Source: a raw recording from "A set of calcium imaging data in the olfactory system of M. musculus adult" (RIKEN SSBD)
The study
The authors use in vivo two-photon GCaMP imaging of sensory neuron cell bodies, their axon terminals in olfactory bulb glomeruli, and mitral/tufted cells, comparing activity during nasal airflow and during odors.

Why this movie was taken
It is one trial of a series on mechanosensory (airflow) responses, not chosen for what it shows. It films olfactory sensory neuron cell bodies in the epithelium; GCaMP (variant not recorded) brightens when calcium rises. Artificial sniffing is inferred at one cycle per 0.6 s. The site and an unnamed odor are inferred from the folder name 'OE_odor'. Stimulus times are not recorded; odor onset near 49 s is an estimate from other trials in the series. Both panels show the same 509 x 24 µm strip, 0.66 µm per displayed pixel, enlarged 3x. Top: lightly smoothed fluorescence. Bottom: dF/F against the mean of 42-47 s, 3 µm blur: black no change, red to yellow to white increase (+18%, +48%, +90% or more), blue to cyan decrease (-15%, -30%). Frames are 0.106 s apart, each the mean of 3 scans, covering 30.0-59.8 s of a 60 s recording. There is no motion or bleaching correction, and airflow may move the tissue.

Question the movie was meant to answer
Does fluorescence in the sensory neuron cell bodies change during artificial sniffing or around the presumed odor time, and if so where and when?

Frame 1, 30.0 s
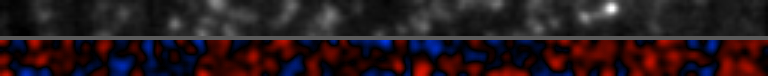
The strip holds cell bodies of olfactory sensory neurons, bipolar cells that each send a dendrite to the nasal surface and an axon to a glomerulus in the bulb. In other work, an odor bound to the single receptor type each neuron expresses raises ciliary cAMP through Golf and adenylyl cyclase III. CNG channels then open, a chloride current adds to the depolarization, and spikes bring calcium into the soma, where GCaMP reports it. About half of these neurons also respond to airflow pressure, apparently through the same cAMP cascade, since mice lacking the CNGA2 channel lose the response [PMC4179545]. Artificial sniffing may therefore drive them before any odor arrives. This trial tests whether it does, and whether the presumed odor near 49 s recruits particular cells.

At this moment the neurons show no coordinated calcium response. GCaMP outlines dim, unevenly labelled somata and one much brighter cell, which could have high resting calcium or simply more indicator. Small increases and decreases lie side by side at scales near one cell or less, as expected from photon noise in dim tissue. Increases somewhat outnumber decreases, so mean fluorescence is about 2% above its 42-47 s level, perhaps from a tissue shift or slightly higher calcium. One frame cannot show whether any cell follows the 0.6 s sniff cycle.

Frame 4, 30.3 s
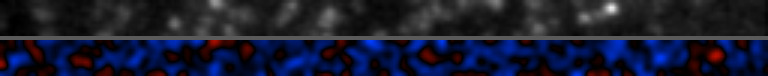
The sensory neurons show no cell-specific calcium response, but fluorescence along the whole strip falls together from slightly above its 42-47 s level to mostly slightly below it. Increases and decreases are still mixed at 30.2 s, and decreases dominate only at 30.3 s, in the dim tissue between somata as well as over them. Somatic calcium is usually cleared, and GCaMP usually dims, more slowly than one 0.1 s frame. Neurons with different receptors also have little reason to fall in unison, so a small focus shift as airflow moves the epithelium, or a change in excitation or detection, is more likely. The bright cell and its neighbour do not visibly move sideways, which leaves depth movement possible.

The interval is half a presumed sniff cycle, so the fall could be sniff-locked, but only repetition every 0.6 s would show that. The slight excess at 30.0 s vanished within two or three frames, too fast for a sustained rise in somatic calcium to be its main cause.

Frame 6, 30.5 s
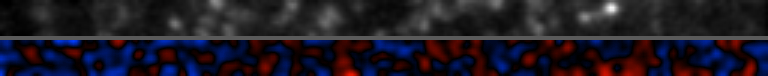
The sensory neurons still show no calcium response that can be tied to individual cells. Fluorescence stays mostly below its 42-47 s level through 30.4 s, then at 30.5 s returns to a mix of increases and decreases. The recovery is uneven: increases become common over the middle and one end of the epithelial strip, around and beyond the bright cell, while decreases remain more common toward the opposite end. They are weak and run through dim tissue as well as somata. Near the bright cell, the increase lies beside its soma rather than on it, which argues against that cell firing.

A slight tilt or depth shift of the epithelium would probably explain this regional change better than synchronous firing, although weak calcium signals from out-of-focus neurons or dendrites remain possible. The fall and partial recovery fit within one presumed 0.6 s sniff cycle, so they are compatible with airflow-driven movement, but less than one full cycle cannot establish a rhythm.

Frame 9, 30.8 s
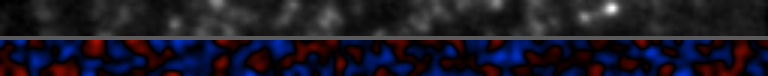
The sensory neurons still show no sustained calcium response in any one soma, but the faint strip-wide swing seen earlier now seems to come round again. Slight increases prevail over most of the epithelium at 30.6 s, increases and decreases are mixed at 30.7 s, and decreases are somewhat more common by 30.8 s. The earlier excess at 30.0 s lies one presumed 0.6 s sniff before this one, so the timing fits airflow, though two weak peaks could still be chance.

The bright cell and its neighbour keep nearly the same brightness and position, and no patch of increase stays on one soma. A signal shared by cells and dim tissue probably reflects slight depth movement or altered light collection, although weak airflow-driven calcium summed from many neurons is not excluded. The lean toward the bright cell's end seen at 30.5 s weakens but persists through 30.6-30.7 s, then fades as the swing falls, so a slight uneven displacement that follows the same cycle remains possible.

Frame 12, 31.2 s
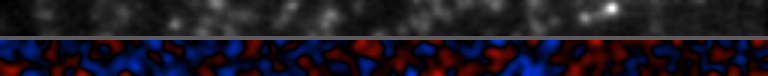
The sensory neurons still show no calcium response confined to individual somata, but their shared fluorescence swing now looks more like a rhythm. Decreases dominate the strip at 31.0 and 31.1 s, about 0.6 s after the dip at 30.3-30.4 s. At 31.2 s the epithelium is partly recovered, with increases common around and beyond the bright cell and decreases persisting toward the opposite end. That regional pattern also appeared one presumed sniff earlier, at 30.5 s, so a slight tilt or uneven displacement of the epithelium is plausible.

The increases spread through dim tissue as well as somata, and both dip and recovery take about one frame. Airflow-driven depth movement therefore still seems likelier than calcium entering and clearing in many neurons together. Two cycles cannot rule out chance, and matching the sniff period would not separate movement from airflow-evoked calcium, since both would follow it.

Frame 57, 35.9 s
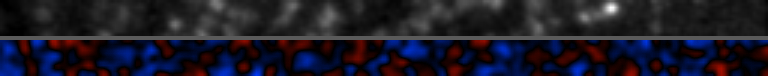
About eight presumed sniffs later, the sensory neurons still show no calcium buildup. The bright cell, its neighbour and the dimmer somata keep nearly the same brightness and position, and no increase persists on one soma. If artificial sniffing is driving these neurons, its effect has not accumulated visibly.

The shared swing persists: decreases dominate the epithelium at 35.2-35.3 s, slight increases prevail at 35.5-35.6 s, and decreases return at 35.8 s before a mixed state at 35.9 s. These dips fall where 0.6 s steps from the earlier ones predict, and the swing now spans about 4% from peak to dip over eight cycles, so chance is unlikely and sniff-locking probable. The quick drop through both cells and dim tissue still favours airflow-driven depth movement over GCaMP's usually slower decay, though a small summed calcium signal remains possible.

The swing is nearly twice as large toward the bright cell's end as toward the opposite end across these cycles, with the same timing. Single frames such as 35.9 s hide this difference, but on average it supports a slight uneven displacement of the tissue.

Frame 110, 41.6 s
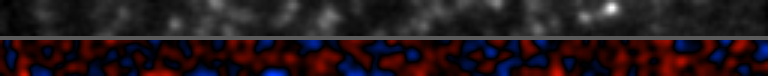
The sensory neurons remain near rest, with neither a calcium buildup nor a visible newly active cell after about nine more presumed sniffs. The bright cell, its neighbour and the dimmer somata stay recognisable at similar brightness, and patches over single cells flip sign within a frame or two. Mean fluorescence has changed by only about 1% over these 12 s, so bleaching or slow adaptation must be small.

The swing remains shared: slight increases at 40.4 and 40.8 s, decreases at 40.7 and 41.1-41.2 s, then increases at 41.5-41.6 s. The spacing looks uneven only because each frame lasts a sixth of a cycle; the period is 0.60 s and the phase has stayed within a few hundredths of a second since the first cycles. Such steadiness points to the artificial sniff rather than to the animal's own breathing. Movement or altered light collection still seems likelier than collective firing. The excesses again lean modestly toward the bright cell's end, as uneven displacement of the tissue would produce.

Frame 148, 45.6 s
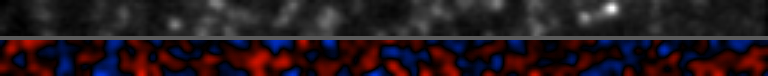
The sensory neurons are still at rest about seven presumed sniffs later. The bright cell, its neighbour and the dimmer somata look as they did at 41.6 s, and no patch of increase stays on one soma. This moment lies inside the 42-47 s reference window, so average dF/F near zero is expected here; the similar raw fluorescence is the better evidence against calcium buildup.

The shared swing continues, with increases prevailing at 44.4-44.5, 45.1 and 45.6 s and decreases at 44.7-44.8 and 45.3-45.5 s. These dips still fall close to 0.6 s steps counted from 30.3-30.4 s. Phase held this long fits a regular driver such as the artificial sniff. Airflow-driven movement remains the likeliest link, though summed calcium could share that timing. The bright cell's end is raised at 45.2 s and lowered at 44.7 s, as a swing of greater size there would produce; over these cycles it is about 1.6 times larger than at the opposite end. This is the baseline for judging the presumed odor near 49 s.

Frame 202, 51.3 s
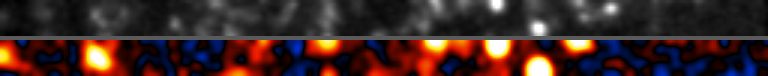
A sparse subset of the sensory neurons has begun to hold raised somatic calcium, the first cell-specific response in this trial. Seven soma-sized responders start to rise between 48.5 and 48.9 s, compatible with the presumed odor near 49 s. Their calcium climbs in steps about one presumed sniff apart, near 48.6, 49.2 and 49.8 s, so each sniff probably brings another dose of odor before the last calcium has cleared. Two neurons, much dimmer than the bright cell at 45.6 s, reach the +90% display limit by 49.3 s and by 51.3 s match or outshine it; three others reach the limit at their centres by about 50 s. Several weaker patches rise by about 25-35%. Most other tissue stays near baseline, as expected if the odor binds only some receptor types and opens the cAMP cascade in those cells.

Sniffing alone probably does not explain this, since some thirty earlier cycles recruited no visible cell, although an airflow change at odor delivery could contribute. The bright cell barely changes, so it probably lacks a suitable receptor, or its GCaMP is near saturation.

The weak shared swing continues, with excesses near 50.5 and 51.0 s, and adds sniff-timed sags to several responders, but none returns to baseline between sniffs. Repeated odor drive and slow GCaMP decay could both sustain them. Movement cannot readily produce such persistent, selective increases.

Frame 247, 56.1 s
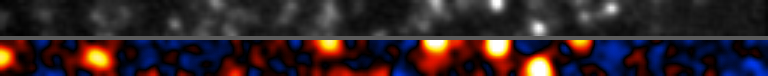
The same sparse set of sensory neurons still holds raised somatic calcium about eight presumed sniffs later, but the response is partly declining. Seven soma-sized increases remain in place and no new strong responder has joined. The centres of the two strongest cells stay at the +90% display limit, which hides their changes there, but the saturated area has shrunk in both and raw fluorescence shows that both have dimmed. Decline differs between cells: the responder beside the bright cell's neighbour has lost nearly two thirds of its increase and the one toward the opposite end more than a third, while three others have lost almost none. The weaker patches have roughly halved, and some are back in the background flicker.

This partial fall could reflect adaptation. In other work, calcium-calmodulin lowers the affinity of CNG channels for cAMP, and calcium-dependent phosphodiesterase may also act, though fast adaptation may not need it [PMC4140790]. Falling odor concentration or odor offset would look similar, and the stimulus times are unknown. GCaMP decay alone would be unusually slow for this persistence, so continuing odor drive or slow calcium clearance is probable.

The shared swing still dips near 55.0 and 55.6 s, yet the active cells stay raised through both dips, which further separates their response from tissue movement.

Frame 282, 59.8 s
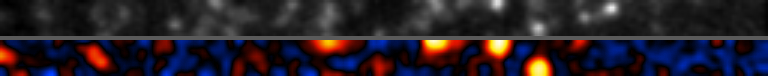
The responding sensory neurons are losing somatic calcium but have not returned to rest as the recording ends. All seven responders are weaker than at 56.1 s, and all stay above the background flicker. Four of them, including the two moderate ones nearest and farthest along the strip from the bright cell that had already begun to fall, have lost roughly a third to two fifths of what remained, and one between them only about a sixth. The two strongest have dropped below the +90% limit across their somata. The responder beside the bright cell's neighbour is now the weakest, at about +20%. The bright cell is steady and no new responder has joined, so general dimming is unlikely.

The shared swing dips near 58.6, 59.3 and 59.7-59.8 s, which exaggerates the final drop, but the active cells are also weaker at the last dip than at 58.6 s. A fall over seconds probably reflects adaptation or fading odor, with slow calcium clearance; without stimulus times, these cannot be separated.

Overall, this trial shows a sparse response near the presumed odor time, but no resolved cell-specific calcium response to sniffing alone. Weak airflow-evoked calcium could still be hidden in the shared swing.

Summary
Each olfactory sensory neuron normally expresses one receptor type. In other work, odor binding raises ciliary cAMP, opens CNG channels and triggers spikes that bring calcium into the soma. Here, from 30.0 s to about 48.5 s, no soma held raised calcium despite roughly thirty presumed sniffs. Fluorescence swung by about 4% from peak to dip across cells and dim tissue, every 0.60 s and with steady phase, probably from airflow-driven tissue movement.

A sparse subset then responded. Seven soma-sized responders began to rise between 48.5 and 48.9 s while most neighbors stayed near baseline. They climbed in steps about one sniff apart. The two strongest reached the +90% display limit by about 49.3 s. The kymograph crosses a moderate responder near the end far from the bright cell, which reached the limit at its center around 50 s and stayed near it until about 53 s.

All weakened by 59.8 s, but none had returned to baseline. Receptor-cascade adaptation or fading odor, with slow calcium clearance, could explain this. The brightest resting cell never showed a clear increase.

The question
The movie answers partly. Around the presumed odor time, the answer is clearly yes: selected somata brighten from about 48.6 s, are strong at 51.3 s and partly decline by 59.8 s. Persistence, soma-sized patches and quiet neighbors argue against movement or bleaching, and the same seven cells respond at the same time in three companion trials. The cause is less certain, because odor identity and timing are inferred and airflow could have changed at delivery.

For sniffing alone, fluorescence does change, in step with the presumed sniff, but no soma shows a calcium response that can be separated from movement. Averaged over cycles, the swing is larger toward the bright cell's end and differs between somata; a few spots even dim while the rest brighten. That pattern repeats across trials and suits small tissue displacement better than calcium, but small airflow-evoked signals cannot be excluded. The movie includes no onset of sniffing or sniff-free period.

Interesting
1. Responders decline at different rates. By the last second, the one beside the bright cell's neighbor has lost nearly 80% of its 51.3 s increase, while another keeps about 85%; companion trials show the same contrast. Receptor affinity, adaptation or calcium clearance may differ. Confidence is moderate, since some somata are cut by the strip edge and the strongest saturate the display. Test with an odor dose series, known offset and wider imaging.

2. The responders climb in steps near 48.6, 49.2 and 49.8 s, one presumed sniff apart. Calcium or odor may accumulate across sniffs. The steps recur in the companion trials and in several cells exceed the shared swing, although movement adds to the sags between them. GCaMP kinetics and odor arrival are unknown. Test by varying sniff rate and measuring odor concentration.

3. The same seven somata respond in all four trials, with similar onset and ranking, and the bright cell in none. This suits fixed receptor tuning and argues against spontaneous activity. Confidence is high for the repetition, lower for the cause, since every trial shares the presumed odor and airflow sequence. Test with a different odor and with clean air switched on the same schedule.

